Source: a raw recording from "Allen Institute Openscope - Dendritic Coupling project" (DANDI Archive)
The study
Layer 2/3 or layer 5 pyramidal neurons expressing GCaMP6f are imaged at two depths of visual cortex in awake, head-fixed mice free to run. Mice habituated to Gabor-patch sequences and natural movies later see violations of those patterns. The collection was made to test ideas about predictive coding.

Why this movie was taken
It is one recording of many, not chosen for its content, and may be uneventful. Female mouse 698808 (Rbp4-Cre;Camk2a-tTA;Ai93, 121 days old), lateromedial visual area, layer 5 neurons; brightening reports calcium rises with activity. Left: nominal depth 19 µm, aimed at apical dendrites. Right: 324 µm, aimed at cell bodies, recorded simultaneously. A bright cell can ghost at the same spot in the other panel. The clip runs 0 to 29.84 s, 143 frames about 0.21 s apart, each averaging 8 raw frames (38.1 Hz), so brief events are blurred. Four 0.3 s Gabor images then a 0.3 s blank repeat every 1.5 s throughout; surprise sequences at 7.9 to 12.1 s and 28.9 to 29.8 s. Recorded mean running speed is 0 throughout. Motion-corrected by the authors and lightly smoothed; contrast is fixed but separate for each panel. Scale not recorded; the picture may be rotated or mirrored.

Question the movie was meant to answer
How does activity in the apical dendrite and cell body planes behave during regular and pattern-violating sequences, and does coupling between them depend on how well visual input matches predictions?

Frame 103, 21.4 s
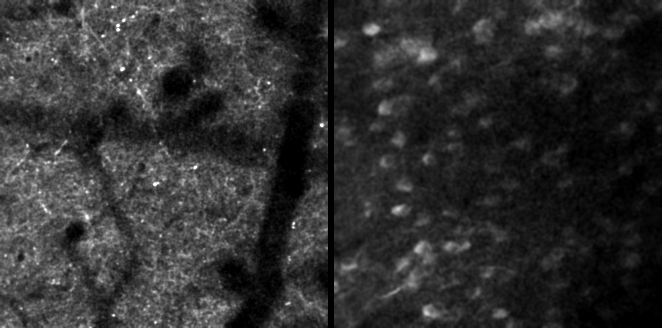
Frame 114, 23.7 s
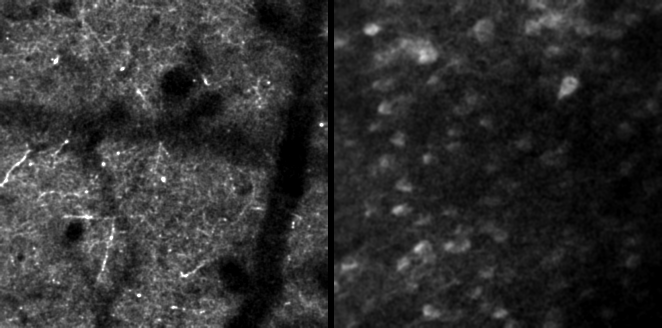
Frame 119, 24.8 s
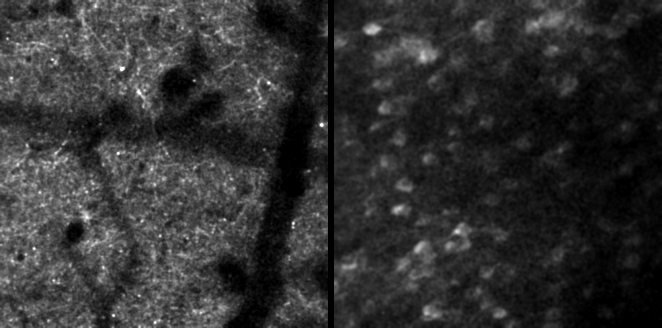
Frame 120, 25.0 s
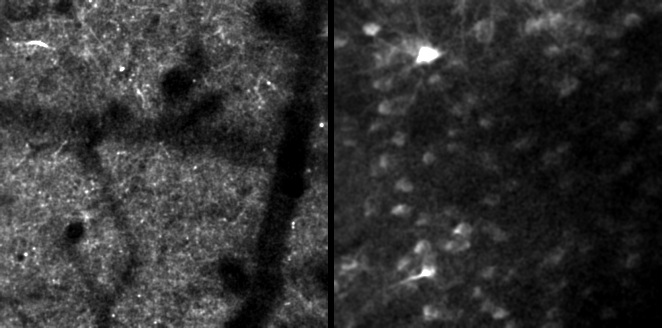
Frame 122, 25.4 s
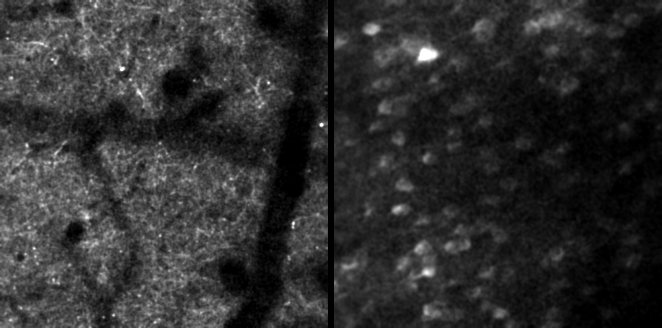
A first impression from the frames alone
Rows of puncta light at successive places and outlast dendritic flares. Seen: puncta are distinct in the upper tuft plane by 21.2 to 21.4 s, below the horizontal vessel around 22.1 s, and near the lower edge through about 24.6 s. The lower row lights again around 26.9 to 27.5 s. Dendritic branches clear in a few tenths of a second, but these stay bright for a second or more. Established: Rbp4-Cre can label layer 5 neurons in other cortical areas too, and layer 1 receives long-range axons. Inference: some puncta may be boutons of layer 5 axons arriving in layer 1, so the plane aimed at dendrites could also carry a feedback-like axonal signal. Clustered spines or dendritic varicosities remain possible.

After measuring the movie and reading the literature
Bead-like axon rows active among imaged dendrites
In a recording aimed at the top branches of brain cells in one mouse, three strings of tiny beads lit up for about a second, longer than the branches did, and one string lit up at the same spot in a recording three days earlier, so they are probably axons (output fibres) mixed into the picture.

Layer 1 of cortex holds both the tips of apical dendrites and the axons that contact them. This recording was aimed at the dendrites. The first reader saw rows of dots that lit in turn and outlasted dendritic flares.

First, what could not be tested. There is no axon marker, no depth stack and no known source area, and no parent cell was found in the deep plane. The claim rests on shape, timing and one match across days, in one mouse.

The three rows are real. They become active at 21.3 s, about 21.8 s, and from 21.9 to 24.4 s, the last returning at 26.5 to 28.2 s. Six row events last 0.42 to 1.04 s (five of six at least 0.63 s); 15 dendrite-like bursts last 0.21 or 0.42 s (p=0.0003). Only the lower row exceeds a second. Most puncta elsewhere are brief (20 of 116 reach 0.8 s), so length belongs to these rows, not to dots in general. Motion is at most 0.2 pixel and drift proxies follow the rows weakly. Averaging, smoothing and shrinking the raw frames would not create spaced beads. The upper-to-lower order occurred once and was not repeated, so it is not a wave.

Dendrites in this movie light along their length, while the rows fall to background between many dots. Published work reports larger calcium signals at terminals than along the flanking axon (PMC6664352). The best check was the same mouse three days earlier. The upper row's pattern reappears in one event of about 0.9 s, at exactly the five-pixel shift of the underlying tissue. With a null that searches all frames, 0 of 1758 placements match as well (0.52 against a maximum of 0.46). Five of six beads take part strongly. A match 29 days earlier is only probable: it barely exceeds its null (0.53 against 0.51) and is two pixels off. The middle row is suggestive at three days (2% of placements do as well); the lower row does not match.

I infer bouton-bearing axons, about 80% for the upper row and less for the others. A thin or weaving varicose dendrite is the main rival. The feedback origin is untested: local layer 5 collaterals would look the same. Long events may reflect spike trains or slow clearance.

Axonal label in layer 1 of this line is expected (PMC11469677), and contamination is a stated risk (PMC6974354). The companion papers' passages read here do not discuss axons. What is left as new is a modest case: active beaded rows in a dendrite-aimed plane, one recognisable three days apart. Such rows should be sought, and removed, before dendrite-soma coupling is computed.

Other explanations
1. Varicose thin tuft dendrite, or a dendrite weaving through the focal plane, about 12%. For: weaving could give separate spots, and the 29-day match looks partly continuous. Against: flaring dendrites in the same movie are continuous and last 0.21 to 0.42 s; bead positions of row A held over 3 days at nominal depths of 13 and 19 um.
2. Spines on an out-of-focus dendrite, about 6%. For: spines are punctate. Against: gaps of several pixels, whole-row coherence, no shaft seen.
3. Axial drift or motion, under 2%: rows switch on and off at different times, proxies correlate weakly.
4. Crosstalk, under 1%: little change at the same deep-plane sites.
5. Chance alignment: under 2% for A, about 5% for C, about 20% that the right part of row B is a different process.
6. Longer duration comes from slower calcium clearance or indicator handling in the process rather than longer firing: untested. Slow rises (0.2 to 0.8 s) and several peaks in C favour trains.

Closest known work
Nearest opened: PMC11469677 (matched passages), which says Rbp4-Cre label in layer 1 is "likely of axonal or dendritic origin" and that the line includes intratelencephalic and pyramidal-tract neurons. Same: axons of this line in layer 1 are expected. Differs: anatomy in somatosensory cortex, no activity. Left as new: beaded rows seen active in a dendrite-aimed LM plane of this line, and one row recognised again 3 days apart.
PMC10192216 (opened, matched passages): same Rbp4-Cre;Camk2a-tTA;Ai93 line, layer 1 at 20 um, ROIs taken as apical dendrites. Differs: V1, no axonal ROIs discussed in the passages returned.
PMC10860604 (opened, matched passages): companion study of pattern-violating stimuli; same difference.
PMC6974354 (opened, matched passages): warns that contamination from axons or dendrites of other labelled neurons can look like local dendritic activity. Differs: sparse label, V1, no axonal rows in the passages returned.
PMC9247711 (opened, matched passages): boutons of frontal axons in layer 1 of V1; those correlated above 0.7 merged as one axon. Rows here are about 0.71 to 0.85. Differs: axons labelled on purpose.
PMC6664352 (opened, matched passages): calcium signals larger at terminals than in flanking axon.
PMC10244179 (not opened, abstract only): LM feedback to V1 engages dendrites.

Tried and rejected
Drift and brightness proxies: no match. Deep-plane partner of each row: best r 0.59 to 0.73, below the rolled 95% null (0.64 to 0.87), so no parent cell; a lower-left streak accompanies row A (r 0.73) but not significantly. Automatic grouping in other movies: same mouse 12 vs 8 and 13 vs 7, barely above the shuffled null in dense activity; other mice 2 vs 0.13, 3 vs 0.7 and 0, with the positive groups including continuous dendrites on inspection; not counted as repeats. Row B and C across days by bead correlation: B p 0.047 (3 days) and 0.71 (29 days), C 0.29 and 0.77; by template: B 0.02 and 0.18, C 0.83 and 0.60. First template null was too lenient and is replaced by a check. The site-level duration test (p about 1e-7) counts sites on one process as independent and used stricter selection for row puncta; replaced by the event-level test. A wave across rows: order not repeated. Stimulus alignment: one to three events per row, not testable; row A's probable 29-day event falls at about 6.3 s on a blank screen.
Processing: averaging 8 raw frames blurs events to 0.21 s and would shorten or hide none of the 0.8 s ones, but makes dendritic bursts of one frame look no shorter than 0.21 s; 0.8 px smoothing and shrinking cannot create spaced beads; motion correction error is limited to 0.2 px. The 30 s excerpt limits event counts. The comparison movies were denoised by the authors, which can alter weak puncta and timing, so missing rows there are weak evidence.

